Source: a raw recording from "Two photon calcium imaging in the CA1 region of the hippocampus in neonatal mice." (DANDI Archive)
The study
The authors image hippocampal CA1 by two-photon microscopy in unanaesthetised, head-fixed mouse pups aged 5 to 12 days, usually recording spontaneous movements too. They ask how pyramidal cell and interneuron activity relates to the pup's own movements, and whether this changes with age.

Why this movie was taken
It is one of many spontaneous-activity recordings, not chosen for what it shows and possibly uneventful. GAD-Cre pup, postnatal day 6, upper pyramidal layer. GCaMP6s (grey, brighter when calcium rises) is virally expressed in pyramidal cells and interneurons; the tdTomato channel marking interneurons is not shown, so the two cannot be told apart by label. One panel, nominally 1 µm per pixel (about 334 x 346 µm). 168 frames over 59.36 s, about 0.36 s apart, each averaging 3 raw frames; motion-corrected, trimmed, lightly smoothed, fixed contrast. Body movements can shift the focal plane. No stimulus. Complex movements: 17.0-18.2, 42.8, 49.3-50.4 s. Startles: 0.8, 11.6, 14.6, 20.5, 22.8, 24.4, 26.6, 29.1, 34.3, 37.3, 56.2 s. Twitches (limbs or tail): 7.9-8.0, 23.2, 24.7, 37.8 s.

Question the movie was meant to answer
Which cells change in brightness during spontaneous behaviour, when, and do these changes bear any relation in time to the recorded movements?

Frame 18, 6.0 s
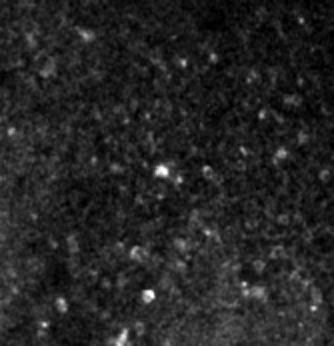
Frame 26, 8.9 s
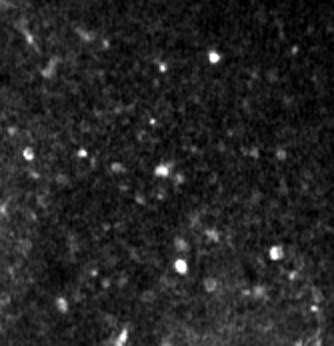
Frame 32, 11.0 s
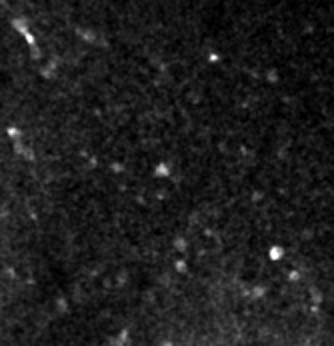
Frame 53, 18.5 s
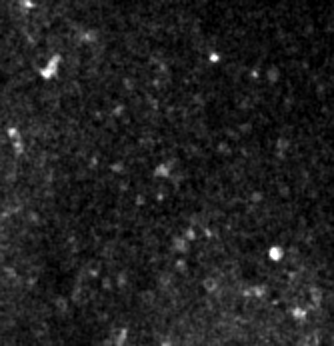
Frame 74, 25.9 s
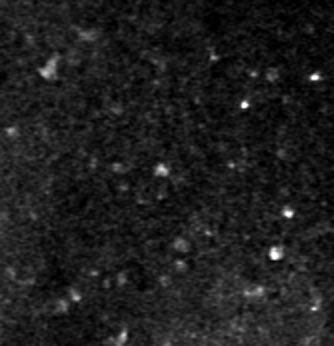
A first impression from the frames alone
One compact profile rises after almost every kind of movement and stays dim in bursts that have no movement. The frames and earlier notes show 14 rises, each within about 0.5 s after a startle, twitch or complex movement. Only the 24.4-24.7 s startle and twitch failed to raise it. It stays dim in the 5-6.5, 32.7-34.1 and 54.7-55.5 s events, when many other cells fire. Known from other work: sensory feedback from movement can drive newborn CA1. Inference: this profile may receive unusually reliable sensory or neuromodulatory drive, as a movement-tuned interneuron or an afferent or dendritic process might. It is smaller than the ring-shaped somata, so it may not be a soma.

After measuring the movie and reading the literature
Three newborn hippocampal spots brighten together after movements
In one minute of recording from one six-day-old mouse's hippocampus, a small bright spot brightened after 14 of 15 body movements, as did a cell far away (14 of 15) and a third spot (11 of 15), while all three stayed quiet in four waves of activity without a recorded movement, though such quietness was common among other cells too.

In one minute from one six-day-old pup, a compact bright profile in upper CA1 pyramidal layer brightened after 14 of 15 separable movements, startles, twitches and complex movements alike, with no comparable rise starting away from a movement. It holds in both halves of the clip, and no shift of the movement times matched it, even allowing for having picked the best of 129 profiles. The count depends on the criterion: 14 at lenient thresholds, 10 at stringent ones, 9 with a strict step detector, but always far above the typical profile. By half-rise, 11 of the 14 responses come within 0.5 s.

Displacement is unlikely: residual shifts are at most 0.22 px, the tissue texture is disturbed only briefly, and the brightening outlasts the movement and decays like a calcium signal. An activity-independent channel would be needed to close this.

The profile is not alone. A ring-shaped soma some 230 µm away also follows 14 of 15, and a third profile 11 of 15. The three keep fluctuating together once the average movement response, global activity and their own decay are removed, more than 99% of distant pairs do, and all miss the same movement. A shared drive to a few profiles is the simplest account.

The second half of the first reader's claim is weaker. The profile and its two partners are indeed flat in four bursts without recorded movement. But 58 of 129 profiles are also silent in all four, since each burst recruits only 10-37% of profiles, and movement followers are no likelier to be silent than the rest: 5 of 9 against 53 of 120, p=0.73. One cannot say from this clip that movement followers avoid bursts.

The cause is untested. Somatosensory input does reach CA1 at this age (PMC10217913), and the source paper reports that movements of either kind raise activity before P9, with a larger share of interneurons active than pyramidal cells. Its per-cell association test would already count cells like these; what I did not find in the passages read is reliability movement by movement and shared fluctuation. Adult hub interneurons also join synchronous events (PMC7486410), so they are not a direct match. Feedback, motor copy and arousal cannot be separated at 0.36 s, nor cell type without tdTomato.

No profile in five movies from other animals is as reliable, though those hold only 4-10 events. The finding is real within this minute, ordinary in kind, and modestly interesting as a lead for the full session.

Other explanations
1. Focal or lateral displacement (about 4%). Against: rises outlast the movement and decay with fitted time constants 0.5-1.5 s; tissue-mesh correlation dips significantly in only two frames (17.1 and 26.7 s) and is about 0.64 while A is bright; residual shift at most 0.22 px; other ROIs average +7 against A's +99 grey levels. For: mesh correlation does dip slightly in the movement frame at many events, and there is no activity-independent channel.
2. Chance or selection of the best of many (below 1% within this minute): excluded by the best-of-ROIs shift test. A was picked because it stood out in this minute, so its rate over the session may be lower.
3. Burst silence is unrelated to movement-following (about 65%, compatible with the best explanation). For: 58 of 129 ROIs are silent in all four bursts and followers are not enriched. Against: A, B and C are flat in all four although otherwise highly active.
4. A, B and C as parts of one neuron or afferent (about 10%). For: shared residuals. Against: B is a ring-shaped soma; A-C event amplitudes are uncorrelated (rho 0.16).
5. Unscored small movements during the bursts: they would not be movement-free, though A would still be dim in them. Untested.

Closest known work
Nearest: PMC9363116 (opened, in passages), the same dataset. Same: movement-associated CA1 activity at P5-8, in proportions of cells and averages, stronger in interneurons. Left as new: per-movement reliability of named profiles (14, 14 and 11 of 15), and their shared residual fluctuations, in one clip.
PMC10217913 (opened, in passages): P5-6 rats, somatosensory stimuli evoke early sharp waves in about 33% of trials, delay about 188 ms. Same: sensory drive of CA1 at this age. Differs: field potentials and multiunit activity under urethane.
PMC7486410 (opened, in passages): adult early-born GABA hub cells, 9 of 9 recruited by locomotion, 8 of 9 by synchronous events. Same: rare reliably movement-recruited cells. Differs: adult, and they join synchronous events while A-C do not.
PMC11082381, PMC6281370, PMC4995095: search listing only, not opened.

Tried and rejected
Burst avoidance as a trait of movement followers: rejected in this clip (5 of 9 against 53 of 120).
"Each within 0.5 s": 11 of 14 by half-rise.
"One profile": at least A, B and C share the behaviour.
The right-hand neighbour as part of the same signal: different course.
Strict step detector: only 9 of 15 for A, and 5 of 15 for B and C. The fractional-rise score was adopted after seeing this, so I report all thresholds.
Response size against gap (rho 0.76) and baseline (rho -0.88): confounded by clipping, no claim made.
PROCESSING: averaging three raw frames blurs onsets by up to 0.36 s and could hide order or very short events; clipping and gamma 0.8 distort heights, and smoothing can make neighbouring profiles merge. None would create 14 separate rises at movement times. The excerpt (504 of 11,873 raw frames, about 4%) could exaggerate reliability.
Searches gave no closer result.

